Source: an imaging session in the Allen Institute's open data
# A flashed-picture task holds down half the inhibitory cells at the top of visual cortex

Half of the inhibitory neurons recorded in the outermost layer of this mouse's visual cortex were much more active in front of a blank grey screen than during a visual task. They were busy before the task began. When familiar pictures started to flash, they sank within seconds and stayed low, on average, for an hour. In each half-second gap between flashes most began to climb, and the next picture knocked them down again. When the flashes finally stopped, they shot past their original level within three seconds.

Such climbing between stimuli looks like anticipation. In these superficial cells it may partly be an interrupted return to their high grey-screen level. That cannot be the only way to make a ramp, because deeper cells climbed in almost the same way with little preference for grey. All measurements here come from one session in one mouse. Other work is named where it is used, and the mechanisms are proposals.

## The circuit and the experiment

Cortical inhibition comes from several families of interneurons. Parvalbumin cells inhibit the cell bodies of excitatory neurons, and somatostatin cells inhibit their dendrites. VIP cells mainly inhibit somatostatin cells and are inhibited by them in return. Layer 1, at the surface, has its own interneurons, including NDNF cells, which act on the topmost dendrites. Because these families inhibit one another, a stimulus that excites some will silence others.

In this adult male mouse, inhibitory neurons of all families made the calcium indicator jGCaMP8s, so a cell's family can only be guessed. The recording followed 495 cells in primary visual cortex, about 11 times a second, in eight planes 400 µm wide and 34 to 308 µm deep. The top two planes lie roughly in layer 1, and the rest mostly in layers 2 and 3. Activity is given as percent fluorescence above baseline (ΔF/F), and differences as percentage points. For comparisons across the session each cell's baseline is held fixed, and zero does not mean silence.

The mouse was late in its training on a change-detection task. One of eight natural pictures flashed for 250 ms, followed by 500 ms of grey, over and over. Licking when the picture changed earned water. No flash was ever left out. Five minutes of grey came before and after the hour of task, and a 30-second film shown ten times closed the session.

After five impulsive minutes the mouse worked well. It reported 83% of changes up to minute 38 and licked at 9% of the repeats on which a change could have come. Then it largely quit, reporting 7% of changes. It ran during 79% of the task and about nine-tenths of the grey periods. Its speed averaged 30 cm/s while it worked and 26 after it quit.

## Interneurons share out each flash cycle

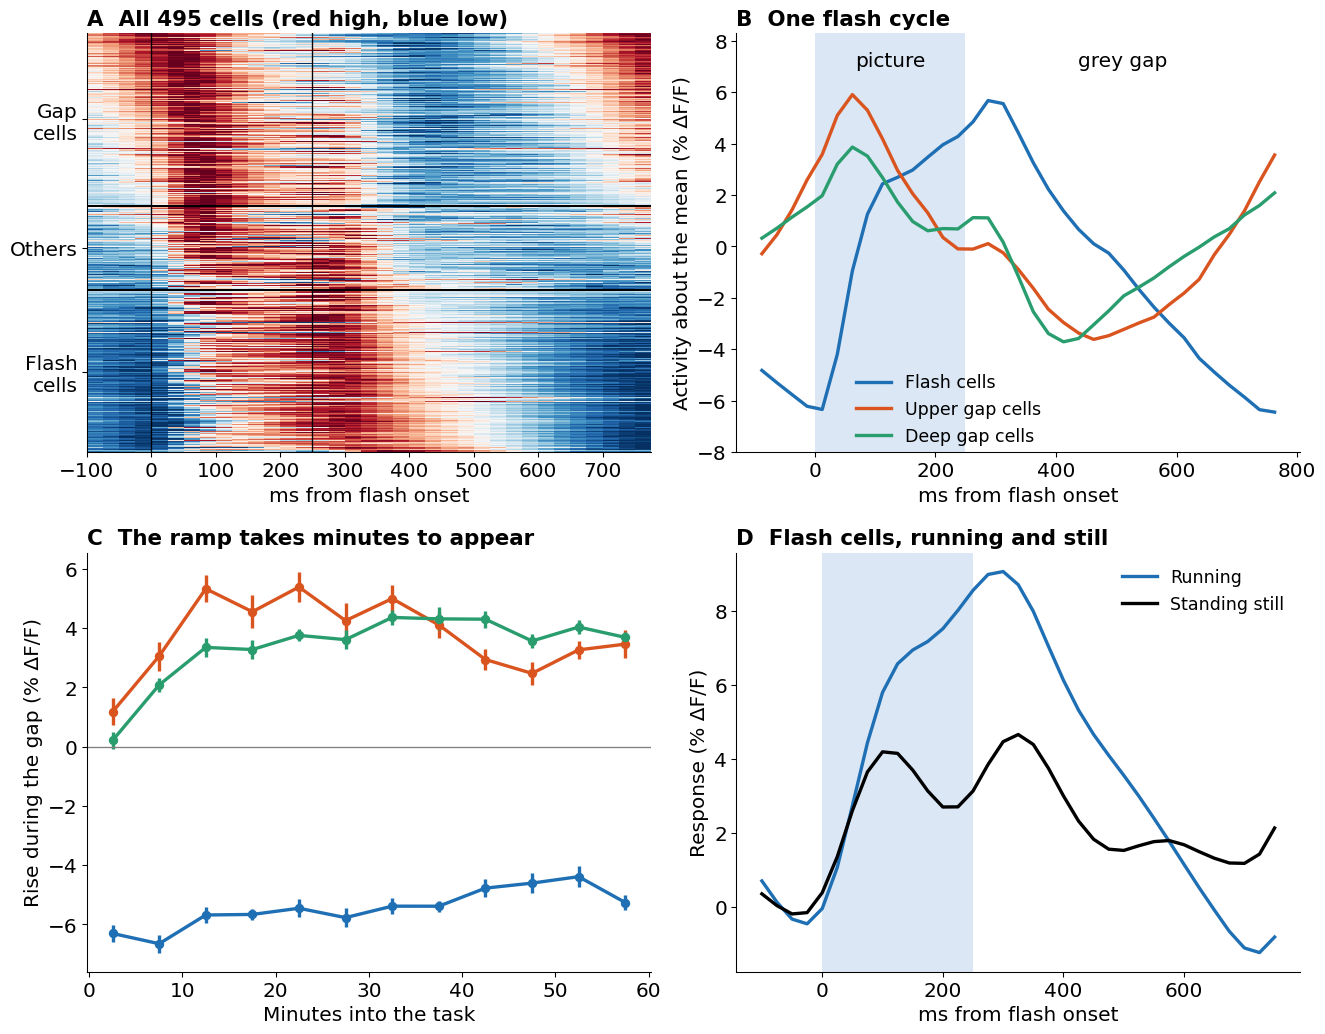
**Two groups take turns.** Of the 495 cells, 191 (39%) rose with the picture and fell through the gap. These "flash cells" typically reached half their response in about 90 ms and peaked as the picture ended. Another 204 (41%), the "gap cells", bottomed out about 440 ms after picture onset. They then ramped up while the screen was blank and peaked about 60 ms into the next picture (panels A and B). The remaining 100 lay in between, so the groups are the ends of a continuum. A cell's place on it was stable, correlating at 0.99 between separate halves of the trials. Both groups were present at every depth.

The mouse braked slightly at each flash and sped up in each gap, but this does not explain the ramp. The rise over the later part of the gap was 4.1 points overall, 4.0 when the mouse stood still and 4.0 when it ran evenly. The surrounding mesh of axons and dendrites, the neuropil, did not ramp on average.

Unexpectedly, the ramp took minutes to build (panel C). In the 104 deep gap cells (192 to 308 µm) it measured 0.2 points in the first five minutes, 2.1 in the next five and 3.4 in the five after that. In the 100 upper gap cells (34 to 151 µm) it grew from 1.2 to 5.3. Flash cells had their full rhythm from the start. Neither running speed nor the pictures shown accounted for the delay. The ramp grew as the mouse settled into the task, but it outlasted the mouse's willingness to work.

Part of the early ramp was probably hidden. At first the picture itself raised deep gap cells by about 4 points, a response that faded within a quarter of an hour and whose decay would cancel a rise in the gap. In their estimated spiking, the ramp already had about half its later size in the first five minutes.

VIP cells are known to ramp between familiar pictures in this task, and to keep climbing when a flash is left out (Garrett et al., 2020, eLife). Two-fifths of the recorded interneurons is a large share for that one family, so others may ramp too. A likely mechanism is that flash cells inhibit gap cells, which recover as the inhibition wears off. The slow growth could reflect adaptation to the pictures, a background drive that builds during the session, or a sense of the rhythm that has to be regained each day.

**Running makes brief responses sustained.** When the mouse stood still, mostly after it had quit, flash cells on average gave one bump as the picture appeared and another as it vanished. When it ran, they kept climbing throughout the picture (panel D). For the same pictures in the same part of the session, running raised the early response modestly, from 3.9 to 5.1 points. It nearly tripled the response late in the flash, from 2.8 to 8.0, and 94% of flash cells shifted in that direction. Across all cells and states, 71 cells (14%) had a distinct response to the picture's disappearance, peaking about 60 ms after it.

Locomotion is known to increase the activity of several interneuron families during visual stimulation (Pakan et al., 2016, eLife). One guess is that it favours a late, recurrent input from the cortex over the first volley from the thalamus. A general rise in gain probably contributes too, since the early response roughly doubled in the estimated spiking.

## What the gap cells do when the flashes stop

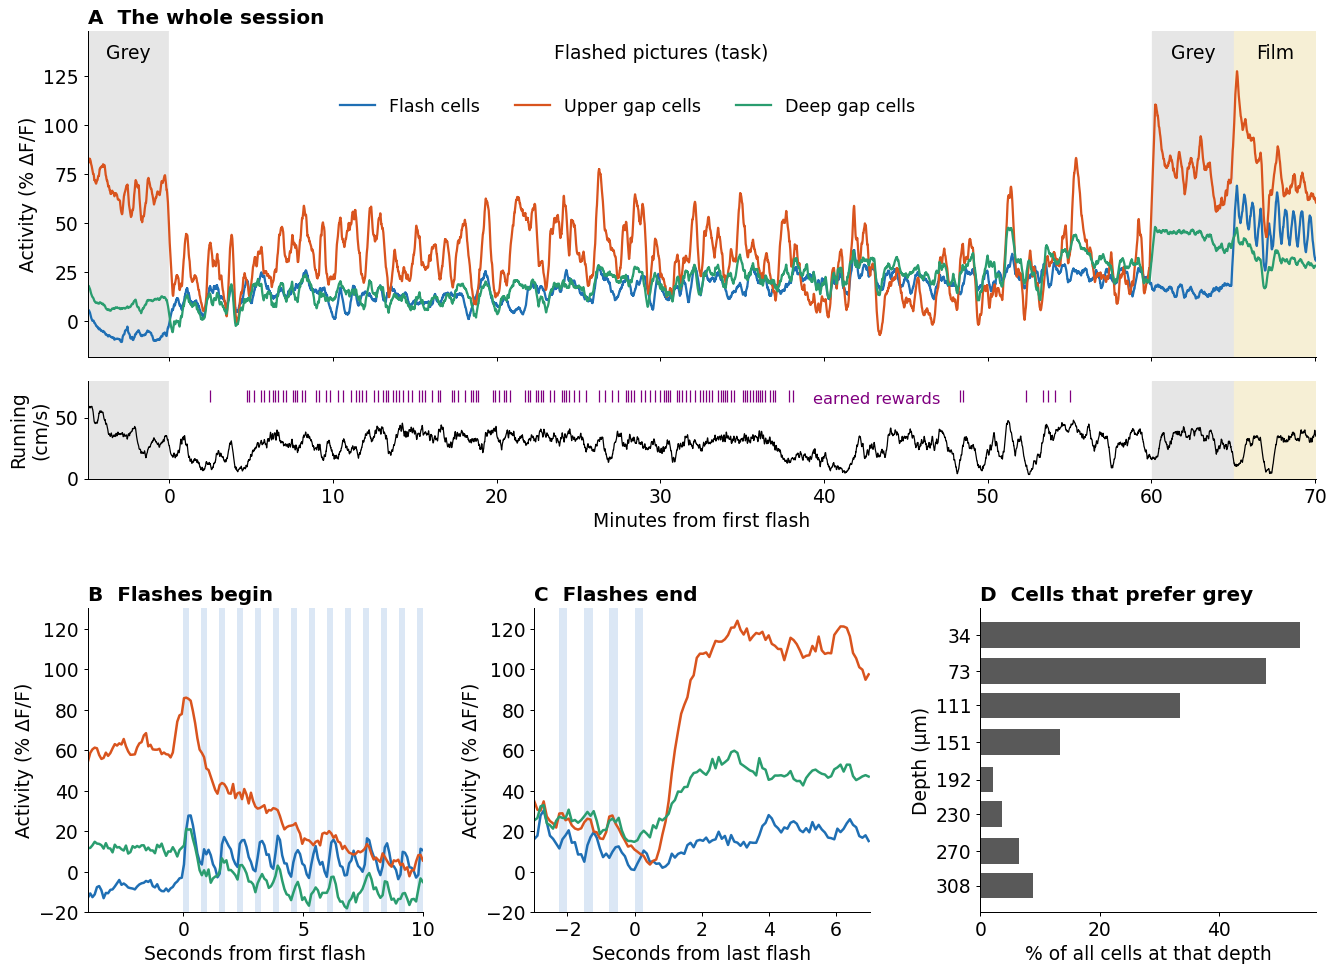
**Upper gap cells are far more active on a grey screen.** They averaged 67% on the grey screen before the task, 31% during the task and 78% on the grey screen afterwards (panel A). At matched running speeds the figures were 67%, 36% and 78%. Of these 100 cells, 93 were more active in both grey periods than in the adjoining five minutes of task. Slow drift cannot easily produce a step down and then a step up an hour later, and flash cells in the same planes showed no comparable steps.

At the start of the task, after a brief unexplained rise, upper gap cells fell from 63% to about 10% in seven seconds (panel B). After the last flash they began their usual ramp, and nothing interrupted it. They went from 4% half a second after that flash began to 60% at 1.2 seconds and about 120% at three seconds (panel C). An ordinary flash cycle swings them by about 10 points, less than a tenth of that climb. Their level during the task also wandered over tens of seconds, and at times matched that on grey.

This preference for grey was strongest at the surface and faded gradually with depth (panel D). Cells that were at least 20 points more active in both grey periods made up 50% of all cells in the top two planes, 33% at 111 µm and only 5% from 192 µm down.

Surprise at a missing picture cannot be the whole explanation, because the cells were already high before the first picture of the day. It may well contribute, though. The climb steepened about fourfold after the next flash was due, and it overshot, averaging 107% over the first half minute and 66% in the fifth minute. Each of these transitions happened only once, and they cannot separate recovery from expectation.

The probable mechanism is a steady excitatory drive that picture-evoked inhibition keeps in check. Other work offers several candidates. VIP cells are suppressed by high-contrast gratings (Millman et al., 2020, eLife). Interneurons of the Sncg class, and some of the Lamp5 class that includes NDNF cells, are also inhibited by gratings (Bugeon et al., 2022, Nature). In auditory cortex, somatostatin cells tightly control the sensory responses of layer 1 NDNF cells (Abs et al., 2018, Neuron). A reasonable guess is that the upper gap cells are a mixture of these types, held down by somatostatin cells among the flash cells.

**Upper and deep gap cells share a ramp but differ over minutes.** Deep gap cells were not especially active on the first grey screen, at 9%. Their level crept upward over the hour, possibly through optical drift, and rose only from 30% to 43% when the flashes ended. During the task they followed running speed more closely than upper gap cells did, with a median correlation of 0.31 against 0.15.

Upper gap cells were 15 points lower (95% interval 9 to 22) once the mouse had quit, allowing for running and picture. They partly rebounded late in the hour, both during and between its brief returns to work, so a link to engagement is only suggestive. Deep gap cells showed no clear change at quitting beyond their steady creep.

The film lowered 62% of deep gap cells by more than 10 points from their grey-screen level and raised only 14% by as much. It lowered about 40% of upper gap cells and raised about 30%, and as a group they stayed high. They averaged 116% on the first showing and 63% on the tenth, still some 30 points above their task level. Flash cells rose from 16% on grey to 49%.

The film therefore argues against the simplest reading, that any visual pattern suppresses the upper cells, or that active flash cells are enough to do so. Something about the repeated pictures, or the task built on them, matters. Familiarity is one candidate, untested here, since novel pictures drive VIP cells whereas familiar ones suppress them (Garrett et al., 2020). Motion and arousal are others. My guess is that the upper cells receive a strong arousal-related input through layer 1, which the film recruits and quitting withdraws. Without a measure of the pupil, arousal cannot be separated from engagement here.

## What the population knows about the pictures

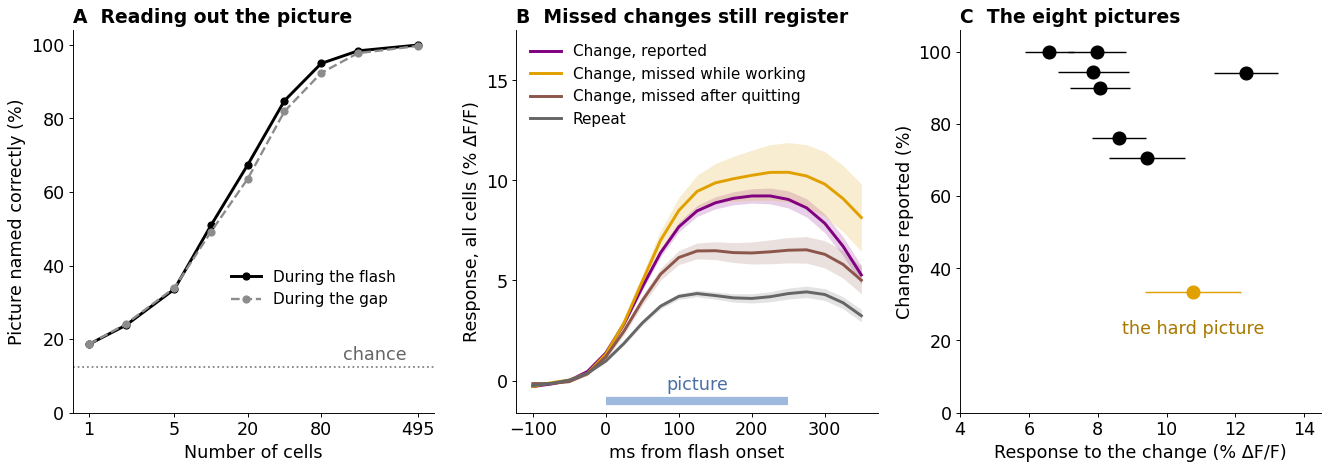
**No recorded cell ignored the screen.** Activity depended on which picture was being shown in 97% of cells. The film drove a repeatable time course in 99%, with a median correlation of 0.44 between showings that was unchanged by allowing for running. Fifteen cells had no clear rise or fall at the average flash, yet all fifteen distinguished the pictures and followed the film. Silent neurons are hard to detect by imaging, so these fractions describe active cells.

Single cells were poor witnesses, but small groups were good ones (panel A). Once a picture had repeated a few times, one randomly chosen cell identified it on 19% of held-out flashes, where chance is 12.5%. Ten cells reached 51%, 40 reached 85%, 80 reached 95% and the whole population 99.9%. Running alone gave 17%. Twenty flash cells scored 80%, against 53% for twenty gap cells. The same cells also reflected behaviour: 20 cells accounted for 34% of the variance in running speed, and all cells for 75%. Each interneuron probably inherits a modest picture bias from the excitatory cells it samples, and the biases differ enough to add up.

The picture could be read almost equally well during the grey gap. Lingering calcium explains part of this, but the ramp itself depended on the picture in about two-thirds of gap cells, and estimated spiking late in the gap still identified the picture 67% of the time. This need not be a memory, since recovery from picture-specific inhibition could look the same. After a change, the old picture's pattern vanished from the estimated spiking within one flash cycle.

**Interneurons register the changes that the mouse misses.** A changed picture evoked nearly twice the response of the repeat before it, 7.9 points against 4.3. The response was reliably larger in 48% of cells and smaller in 6%. The boost was 2.8-fold in the top two planes, 1.4-fold at middle depths and 1.9-fold in the deepest two. Release from adaptation to the repeated picture is the probable cause. Twenty cells ranked a change above a repeat 80% of the time, and the whole population did so 96% of the time.

This signal did not predict the lick (panel B). It measured 8.7 points on 132 reported changes and 9.9 on the 26 changes missed while the mouse was working, a difference that vanished when the same pictures were compared. Repeats that drew a mistaken lick evoked no extra response. After the mouse quit, the response to missed changes was 6.4, or 7.8 when it was running fast. The response had already been shrinking while the mouse worked, so slower running and time in the session could account for the drop.

One picture stood out (panel C). While working, the mouse reported only 6 of 18 changes to it, against 119 of 133 changes to the other seven. It also braked least for this picture during ordinary repeats. Yet changes to it evoked the second largest response of the eight, and the population identified it correctly all 18 times. The picture drove cells strongly even as a repeat, and its extra response at a change was of ordinary size. The information was present in this patch of cortex, so the failure probably lay in how later circuits used it. Strong inhibition might itself weaken the outgoing signal, but another picture evoked an even larger response and was reported 94% of the time.

## Inhibition drops while the mouse drinks

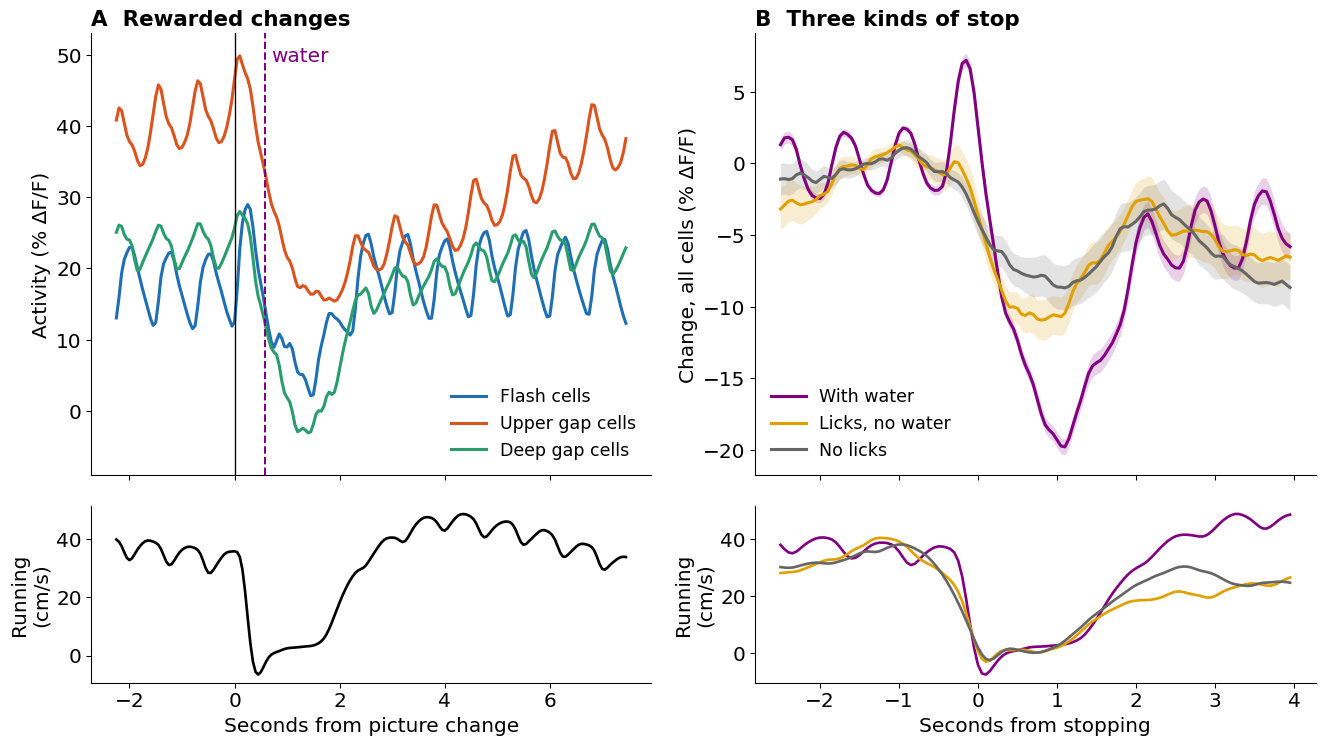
**Collecting a reward quiets nearly every cell.** After a reported change the mouse stopped within about 0.3 seconds and received water at about 0.6 seconds. By 1.5 seconds, mean activity had fallen from 24% to 7%. In all, 87% of cells fell reliably and only 3% rose. Missed changes produced no such fall.

The fall began before the water arrived, and stopping explains about half of it (panel B). Stops without licking lowered activity by 8 points, and stops with unrewarded licking by 10. Rewarded stops, from the same speed and of similar length, lowered it by 18. The ten unrewarded stops with the most licking still gave only 10. Rewarded stops were also more abrupt, followed a picture change and involved faster licking, so the extra fall cannot be pinned on the water itself.

The groups recovered at different rates (panel A). Flash cells were back by 2.3 seconds after the change, about when the mouse regained its speed. Deep gap cells took nearly five seconds, and upper gap cells were still recovering at seven. Movement of the brain during drinking could add to the dip, but would hardly give intermingled cells such different recoveries.

This contrasts with the finding that reward activates most VIP cells across the cortex in mice first learning an auditory task (Szadai et al., 2022, eLife). Here the water was thoroughly expected, and it coincided with a halt in fast running. The likeliest account is that stopping and drinking withdraw a shared excitatory or neuromodulatory drive, which could also mask a small reward signal.

## What the session suggests

In this mouse, the flashing pictures moved activity from one set of inhibitory cells to another. Flash cells were active during each picture, in a pattern specific to that picture and prolonged by running. Gap cells climbed in between, and those near the surface operated far below their level on a blank screen. If the upper gap cells are mainly NDNF cells, the task relieves the topmost dendrites of inhibition and may open them to feedback from other areas. If they are mainly VIP cells, the task frees somatostatin cells and has roughly the opposite effect. Identifying these cells by their genes would help decide between the two.

